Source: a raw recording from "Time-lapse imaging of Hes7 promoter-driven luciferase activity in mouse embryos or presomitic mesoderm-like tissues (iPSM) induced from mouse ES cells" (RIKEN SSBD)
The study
The authors image activity of the promoter of Hes7, a core gene of the mouse segmentation clock, which times somite formation from the presomitic mesoderm (PSM). They film PSM-like colonies induced from ES cells and PSM explants from E10.5 embryos, each with or without the BET inhibitor I-BET 151 (20 µM).

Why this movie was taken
It is the vehicle (DMSO) control for the treated explant, which was recorded on a different day. A tail explant from an E10.5 Hes7-reporter embryo is cultured at 37 C with 1 mM luciferin; DMSO is presumably present throughout, but its time of addition is not recorded. Three panels show the same field: bright-field (left, grey), bioluminescence of a destabilised luciferase driven by the Hes7 promoter (middle, green, 270 s exposure) and overlay (right). Posterior (tail bud) is down, inferred from morphology. 87 frames, 5 min 7 s apart, 0 to 7 h 20 min; the first is the 24th acquired, about 2 h into imaging (inferred). Pixel size is unknown. Luminescence is background-subtracted, spike-filtered and lightly smoothed; contrast is fixed within the movie, so brightness cannot be compared between movies.

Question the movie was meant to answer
How does Hes7 promoter activity vary in space and time in a vehicle-treated explant, and how does the tissue's form change meanwhile?

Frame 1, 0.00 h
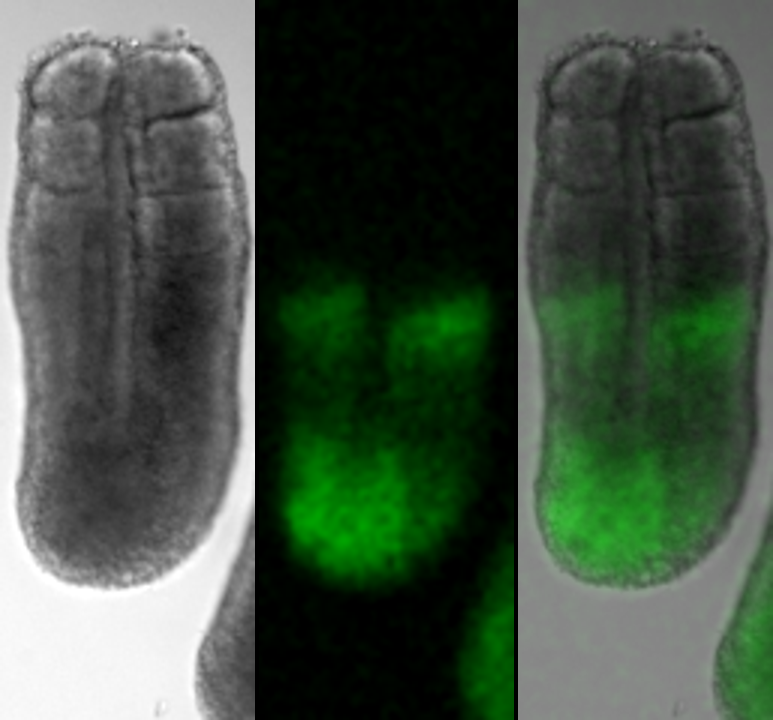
The segmentation clock is running in the unsegmented paraxial mesoderm of this mouse tail. The neural tube and notochord run along the midline, flanked by two strips of presomitic mesoderm (PSM) that join posteriorly in the tail bud, the source of new PSM cells. At the anterior, cut end, two somite pairs are already walled off by clear boundaries, and a fainter furrow behind them on one side may mark the next.

From other work, Hes7 protein represses its own promoter, and the delay plus rapid turnover of mRNA and protein gives roughly two-hour oscillations, coordinated between neighbours by Notch. Phase lags toward the anterior, so expression sweeps forward as a wave, slows and stops where Mesp2 helps set the next boundary. The unstable luciferase reports recent promoter activity with some lag. This vehicle control shows how that rhythm behaves without BET inhibition.

The PSM now holds two phases at once: paired anterior bands, roughly a somite length behind the last clear boundary, probably from an earlier cycle, and a broad active domain in the tail bud, with weakly active PSM between. Somites and midline are silent. The tail bud signal is lopsided, perhaps because of tissue tilt or a phase difference.

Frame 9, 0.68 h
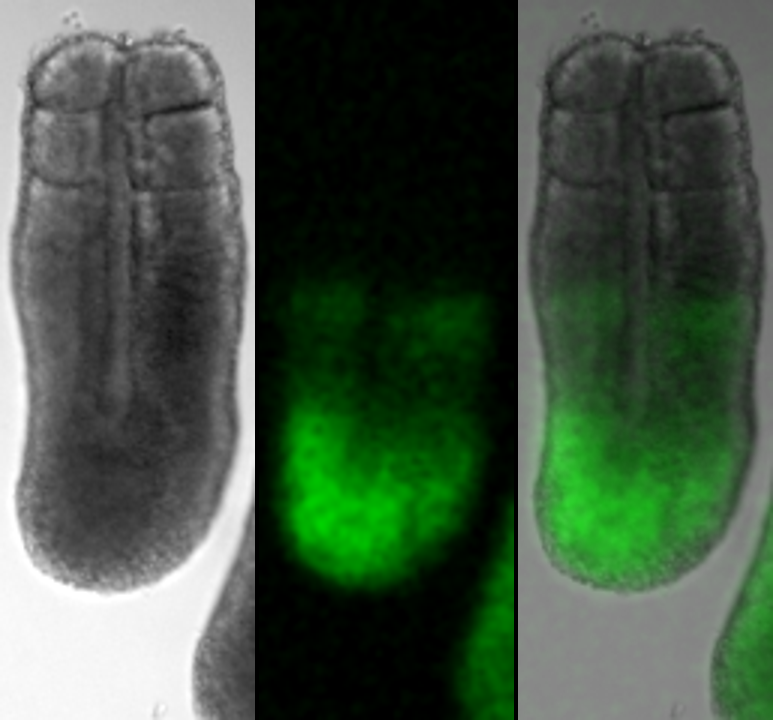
The clock is passing from one cycle to the next: anterior PSM cells are shutting the Hes7 promoter off while tail bud and posterior PSM cells drive it harder. The paired anterior bands fade in place over about 40 minutes, with no clear forward shift, which fits an old wave that has already stopped. Their decay probably combines Hes7 protein repressing its own promoter with fast loss of the unstable luciferase.

The posterior domain meanwhile brightens and its front extends forward, becoming U-shaped as activity climbs the two PSM strips and leaves the midline tissue between them dim. This advance need not involve moving cells; more anterior cells probably switch on later in their own cycle.

The weaker side of the tail bud is now filling in, though its front still lags. That favours a phase difference between sides, but tilt could still add to it. No new somite boundary has clearly formed.

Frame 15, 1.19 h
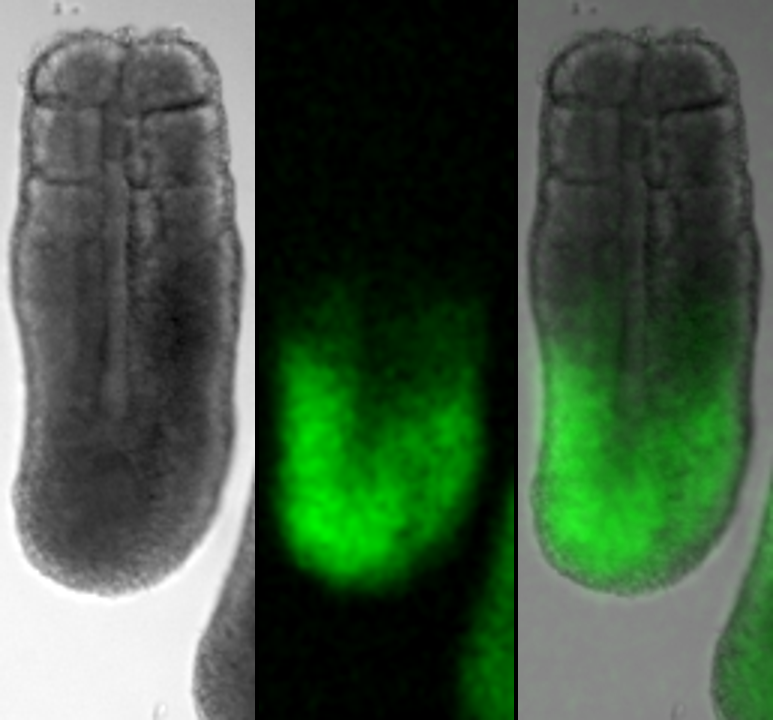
The new Hes7 wave is moving forward through the PSM as successive cells switch the promoter on. Activity climbs both strips and deepens the U, and on the stronger side the front gains nearly a somite length in about half an hour. The somite boundaries and midline tissue barely move over the same period, which strengthens the case for a phase wave rather than bright cells migrating.

The tail bud stays active while the arms extend, so its cells have not yet clearly entered their off phase. The old anterior bands have faded almost completely, leaving anterior PSM nearly silent ahead of the wave.

The other strip also advances and brightens but remains behind and dimmer, consistent with a phase lag plus some effect of tilt or thickness. Adjacent luminous tissue, probably another explant, dims meanwhile, arguing against a general change in luciferin supply. No new somite boundary has clearly formed.

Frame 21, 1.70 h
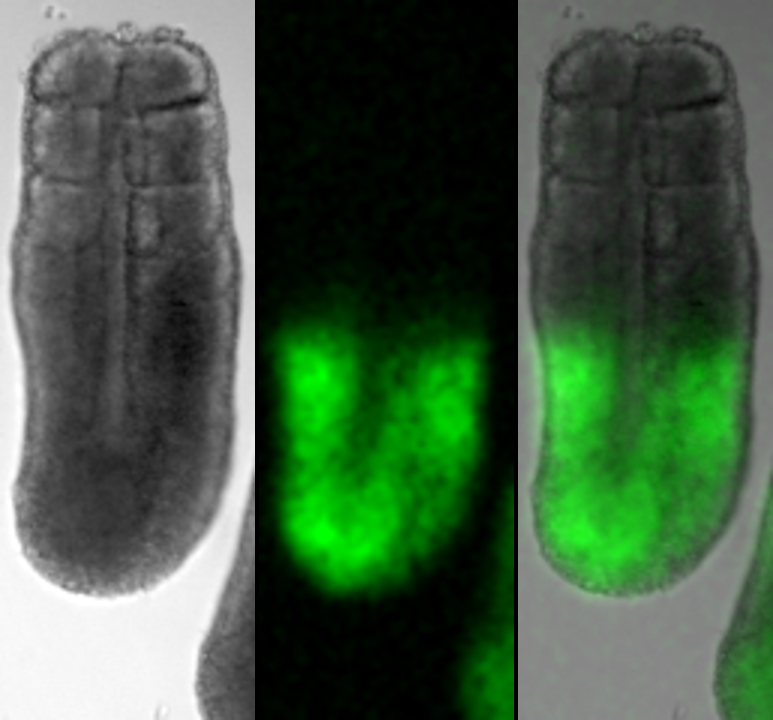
The Hes7 wave is slowing and sharpening as it enters more anterior PSM. On the leading side its front gains only a fraction of a somite length, while the lagging strip brightens and draws nearly level, giving two similar arms with abrupt anterior edges. This catch-up favours a left-right phase lag over tilt alone as the cause of the earlier asymmetry.

Cells at the ends of the arms now match the tail bud in activity, while PSM between them begins to dim, first hinting that the U is splitting. Those intermediate cells are probably starting Hes7 repression, although the tail bud has not clearly switched off.

Meanwhile the tissue is segmenting: a furrow sharpens beside the midline on one side, with a fainter counterpart opposite, about one somite length behind the last clear boundary. It forms in Hes7-silent tissue, near the faded bands, as expected if an earlier cycle set this boundary and cells are now carrying it out.

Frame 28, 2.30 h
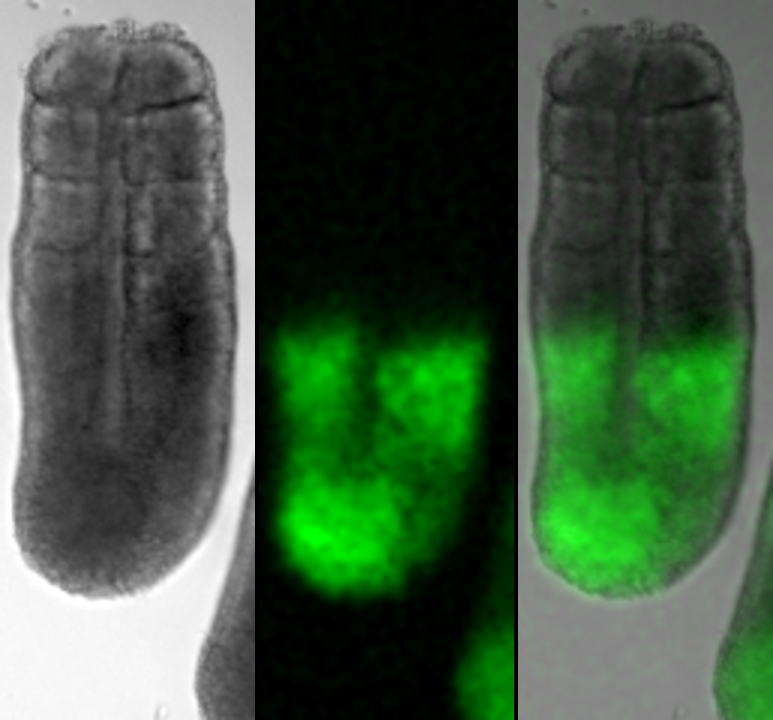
The Hes7 wave has now split into two phase domains. PSM cells midway along both strips have dimmed, leaving paired bands in the anterior PSM and a separate active domain in the tail bud. These intermediate cells have probably entered Hes7 repression, with the unstable luciferase decaying behind the shutdown.

The anterior fronts have almost stopped, roughly one and a half somite lengths behind the third furrow, so the wave is narrowing mainly from its rear. The leading strip's band fades first while the lagging one brightens and fills toward the midline. This reversal supports the left-right phase lag.

The third furrow now crosses more of the strip on one side, setting off a third somite pair, still less sharply than the older ones. A faint new line also appears one somite length behind it on the lagging strip, the first trace of a fourth boundary. The bands-plus-tail-bud layout resembles that at the start, but lies roughly one somite farther back, suggesting nearly one cycle per somite. The leading side and midline of the tail bud have shown no off phase, perhaps because a new cycle overlaps the old one; on the lagging side, posterior activity has dipped by about a quarter.

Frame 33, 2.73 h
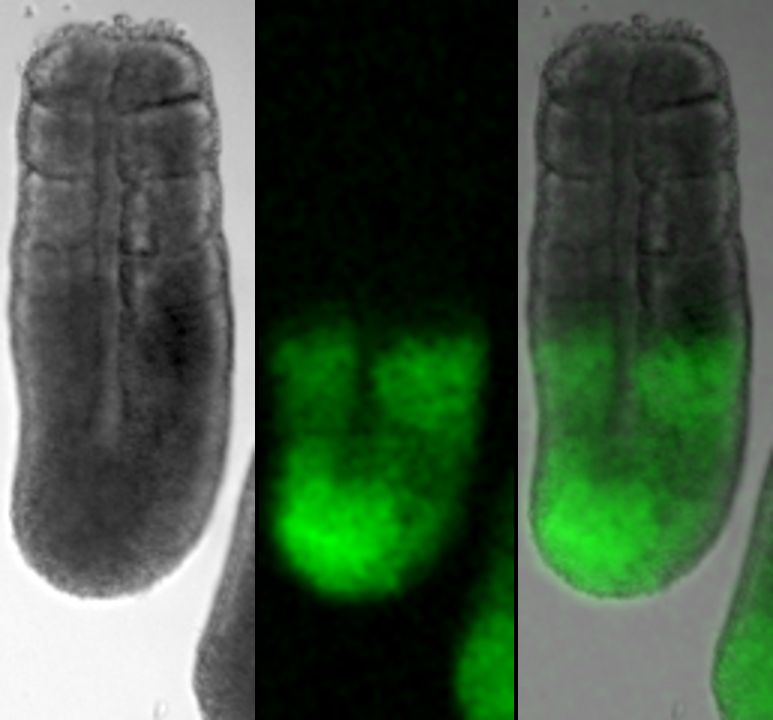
The clock is handing over to another cycle: both anterior PSM bands are shutting down while tail bud cells sustain Hes7 promoter activity. The bands fade nearly in place, the leading strip's further than the other's, as expected if the wave has stopped and its cells are now repressing Hes7. The lagging band has also begun to fall, so it passed its peak later, again consistent with a left-right phase lag.

On the leading side the posterior domain just begins to extend forward and leaves only a dim gap behind the fading band, while the weaker side of the posterior domain has stopped falling and is at its low. This is probably the start of the next wave. With both bands still visible, the layout most resembles that at 0 h, suggesting a period near 2.7 hours, though one repeat gives only an estimate.

Segmentation moves on in the same interval. The third pair's posterior furrow remains, and the line behind it on the lagging strip sharpens into a fourth furrow, running inward from the lateral edge about one somite length farther back; the leading strip shows only a trace. A cleft beside the neural tube also reaches farther back on the lagging side, perhaps paraxial mesoderm separating from the midline.

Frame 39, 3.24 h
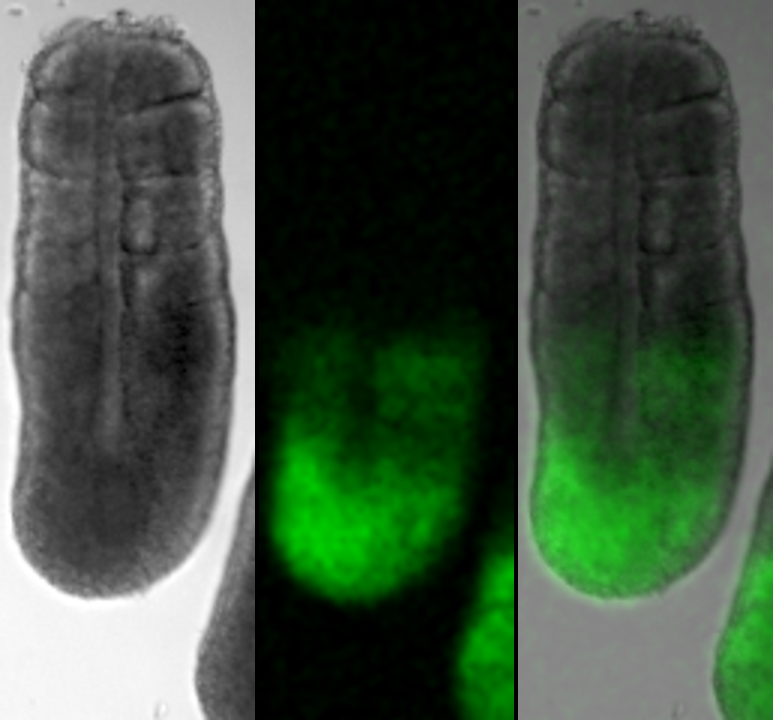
The next Hes7 wave is now under way as the previous one dies out in the anterior PSM. Both old bands keep fading without advancing: the leading strip's is almost gone, and the lagging one loses nearly half its signal in half an hour. This fast, in-place loss fits promoter shutdown, and it means the luciferase is unstable enough to resolve each cycle.

Behind them, activity climbs the leading strip as a narrow arm and fills the weaker side of the tail bud, rebuilding a lopsided U. The same side leads again, so the phase lag has probably carried into this cycle. The brightest tail bud patch dims slightly as activity spreads, perhaps because its cells are passing their peak. The neighbouring explant brightens, arguing against failing luciferin.

This stage most resembles that at 0.6 to 0.8 h, suggesting a period near 2.5 hours. The fourth furrow ahead of the fading bands deepens on the lagging strip and now has a fainter counterpart on the leading one, so a fourth somite pair is being set off in tissue whose Hes7 activity has almost ended.

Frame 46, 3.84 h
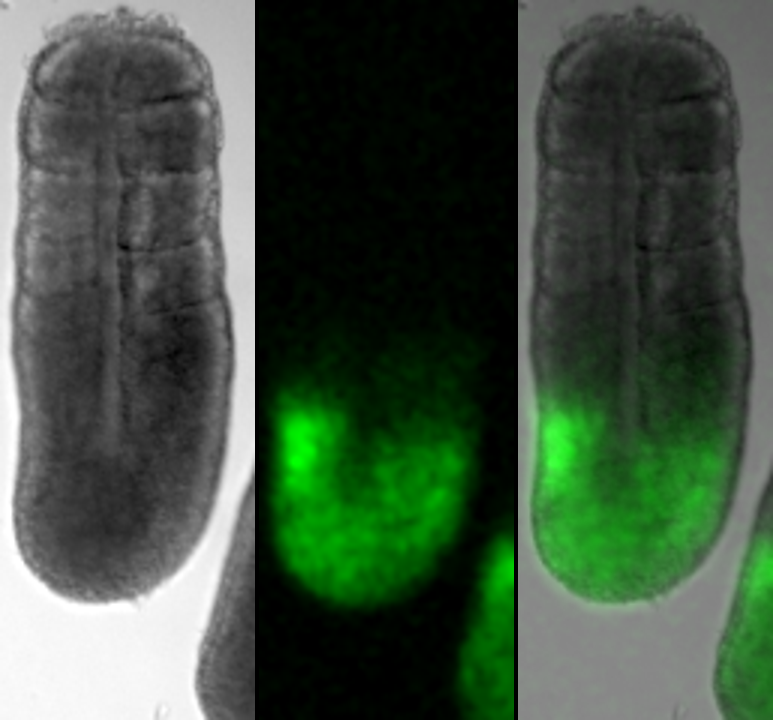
The new Hes7 wave is moving out of the tail bud into the PSM. The leading strip's arm gains roughly half a somite length and brightens at its tip into a compact patch with an abrupt anterior edge. The opposite arm also extends, but stays dimmer and farther back, so the left-right phase lag persists.

The leading side and midline of the tail bud, which showed no off phase in the previous cycle, now dim steadily without going silent. Their cells are probably entering Hes7 repression as more anterior cells peak; residual light may reflect imperfect synchrony or lingering luciferase. The simultaneous rise in the arm argues against luciferin loss. The old band on the lagging side is nearly gone.

Segmentation also advances: the fourth furrow, which was already present, crosses more of the lagging strip and is better defined on the leading one. It lies in Hes7-silent tissue just ahead of the faded bands. It was visible first on the strip whose Hes7 wave runs later, so the phase lag does not simply set which side's furrow shows first.

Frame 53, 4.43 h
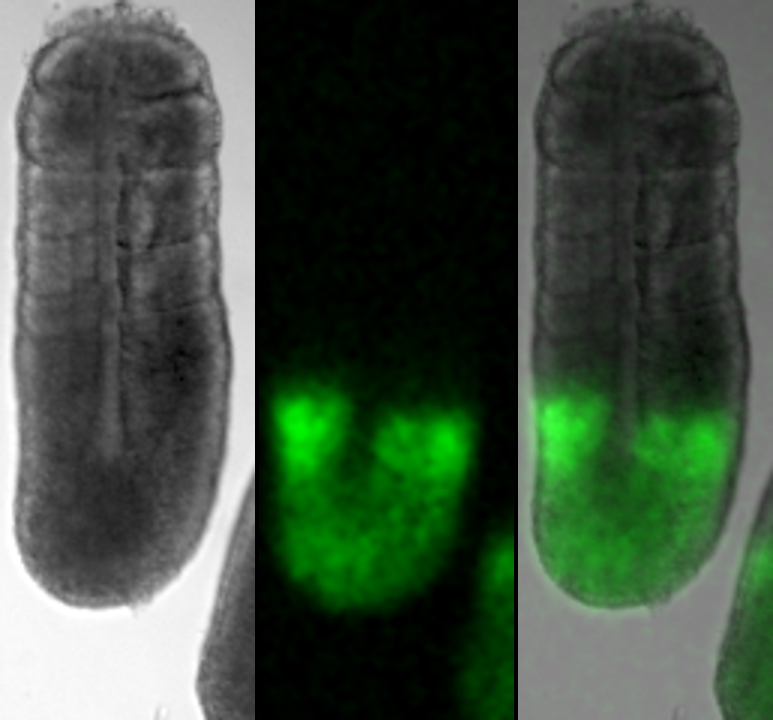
The Hes7 wave is slowing and concentrating into paired bands as it enters more anterior PSM. The leading band's front barely advances; its cells activate the promoter toward the midline, then its brightest part begins to dim late in the interval. Cells at the tip of the lagging strip meanwhile brighten into a compact, sharply edged patch, about three-quarters as bright and still rising. This second catch-up shows that the left-right phase lag recurs, rather than tilt alone setting the asymmetry.

PSM just behind both bands and the tail bud dim while the lagging band rises, so posterior cells are probably entering Hes7 repression. The U has not fully split. This stage most resembles that near 1.7 h, giving a period of roughly 2.7 hours.

The fourth furrow persists on both sides in Hes7-silent tissue, more than a somite length ahead of the bands. A fifth furrow appears behind it on the leading strip from about 4.1 h and by now crosses that strip, with no clear counterpart opposite. The block it encloses is shorter than the previous somite.

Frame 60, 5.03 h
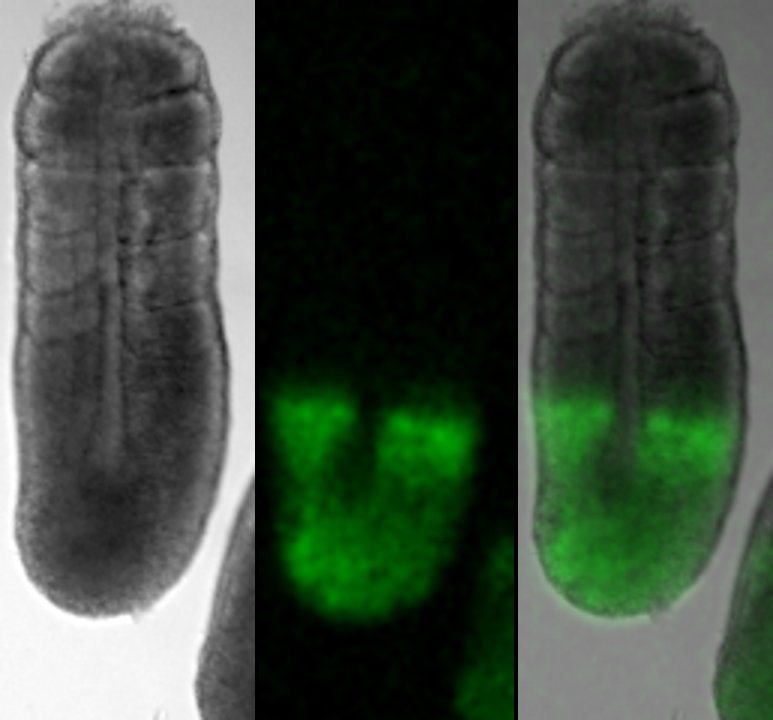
The anterior PSM is ending this Hes7 cycle while the tail bud begins the next. Both paired bands dim with their fronts essentially stationary. The leading band fades most, from its brightest lateral part and from the rear, whereas the lagging band stays brighter and declines later, so the phase lag persists. PSM behind them remains dim, nearly splitting the U. This fits Hes7 repression spreading forward behind an arrested front, with luciferase decay trailing it.

Tail bud cells reach a low near 4.8 h, at about half their earlier peak, then brighten slightly on the leading side, probably re-entering the on phase. This opposite trend argues against luciferin loss, although the neighbouring explant also dims. The stage resembles 2.0 to 2.3 h, giving a period near 2.7 to 3 hours.

The fifth furrow, already across the leading strip, gains a counterpart by about 4.7 h: a line across the medial part of the lagging strip, in Hes7-silent tissue ahead of the bands. Both sides now have this boundary. It still encloses a block shorter than the previous somite, so its final position remains uncertain.

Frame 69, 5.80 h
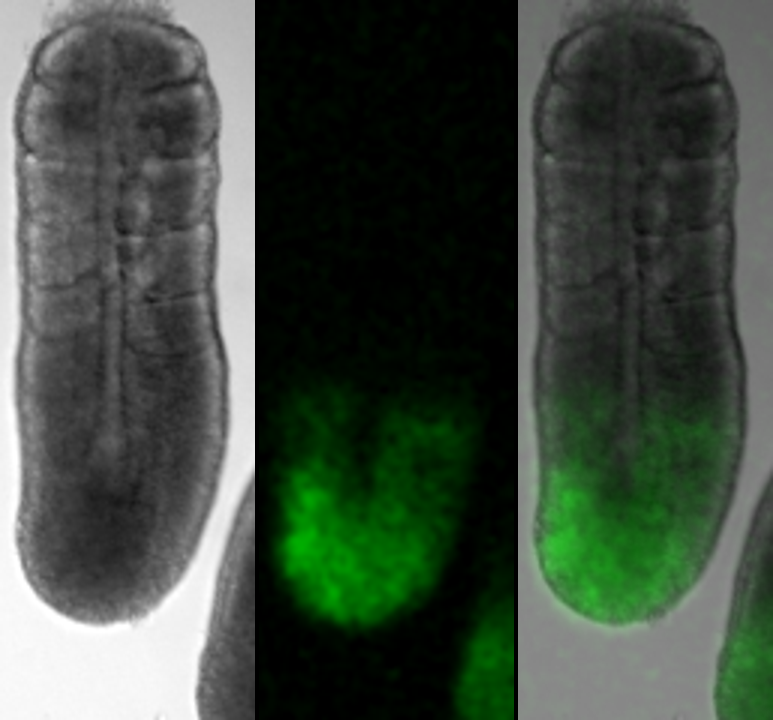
The clock hands over to its next cycle: anterior PSM cells finish shutting the Hes7 promoter off while tail bud cells switch it back on. Both bands fade to a faint remnant without advancing, the leading strip's first. The lagging band dims from its rear and briefly persists as a thin anterior strip, as expected if repression reaches the arrested front last.

Meanwhile the tail bud brightens steadily, confirming re-entry into the on phase, and a short arm starts climbing the leading strip. The same side leads for a third cycle. The neighbouring explant's posterior end brightens too, so luciferin is not limiting. The layout matches that at about 3.3 h, putting the period near 2.5 hours.

The fifth furrow, already present on both sides, becomes a clear curve across the lagging strip in Hes7-silent tissue. It showed first on the leading strip, but the fourth showed first on the lagging one, so the order of furrows gives no consistent sign that the Hes7 phase lag carries into segmentation.

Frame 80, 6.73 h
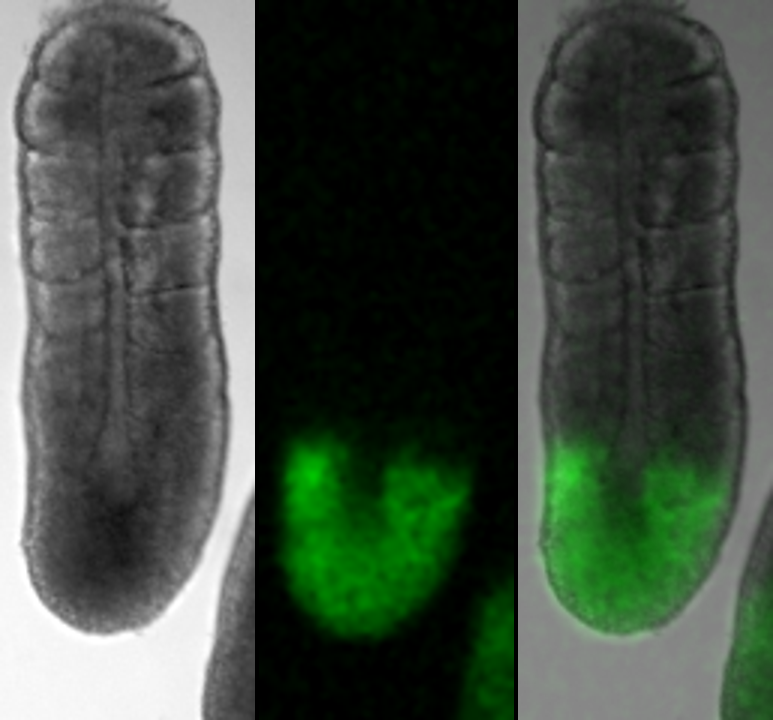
The third Hes7 wave observed is leaving the tail bud as the last of the previous one dies. Both old anterior bands fade in place and are essentially gone by about 6.4 h, so those PSM cells have shut the promoter off and cleared most of their luciferase. Behind them, the leading strip's arm gains roughly half a somite length and its brightest activity shifts to a sharply edged tip. The lagging strip fills in over the same period but remains dimmer and farther back, so the left-right phase lag persists.

The tail bud dims slightly late in the interval, probably as its cells begin Hes7 repression. The arm tip stays bright, which argues against luciferin loss even though the neighbouring explant dims. This stage closely matches 3.7 to 4.0 h, a repeat after roughly 2.7 to 3 hours, but the arm is dimmer than it was then.

No sixth furrow is convincing. The fourth boundary looks smoother on the leading side, perhaps as the new somite rounds up, but this appears abruptly and a focus shift could contribute.

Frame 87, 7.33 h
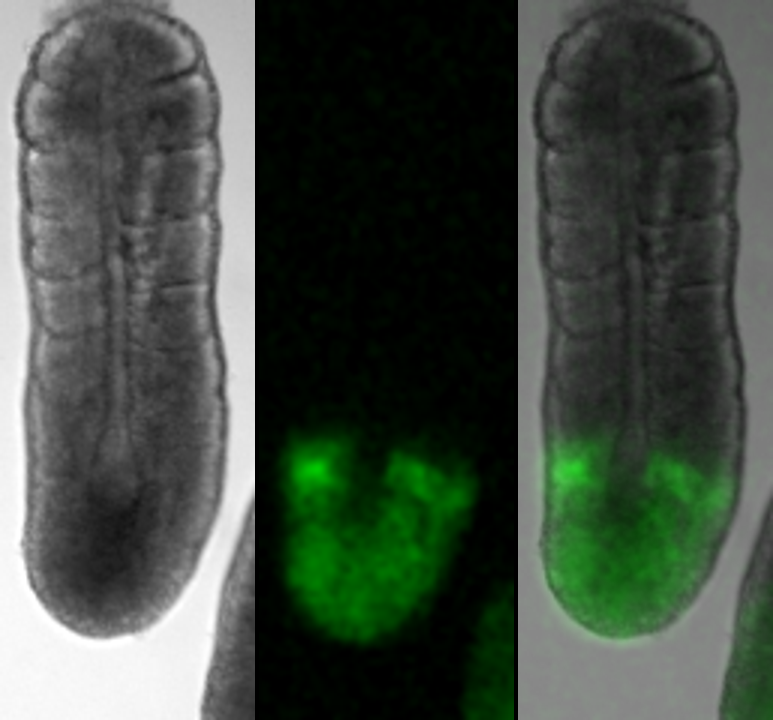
The third Hes7 wave is slowing and condensing into paired bands as it reaches more anterior PSM. The leading strip's front stays almost in place while PSM behind it dims, so a long arm shrinks to a compact bright patch. Those cells are probably entering Hes7 repression behind a nearly arrested front. The lagging strip still gains a little ground, and its anterior cells form an oblique band that stands out as tissue behind it dims. The left-right phase lag has thus lasted throughout.

The tail bud dims modestly but is not silent, and the U has not fully split. The stage resembles 4.0 to 4.4 h, about 3 hours earlier. This wave is weaker, its brightest cells reaching about two-thirds of the level in the previous one. The neighbouring explant's latest pulse was also smaller than its last, so culture or substrate may contribute.

The fifth furrow is now clearer on both sides, about two somite lengths ahead of the bands. A faint step in tissue density behind it on the leading strip may foreshadow a sixth, but is not convincing. The explant has thus completed or added about three boundary pairs over about three waves, broadly consistent with one per cycle under vehicle alone.

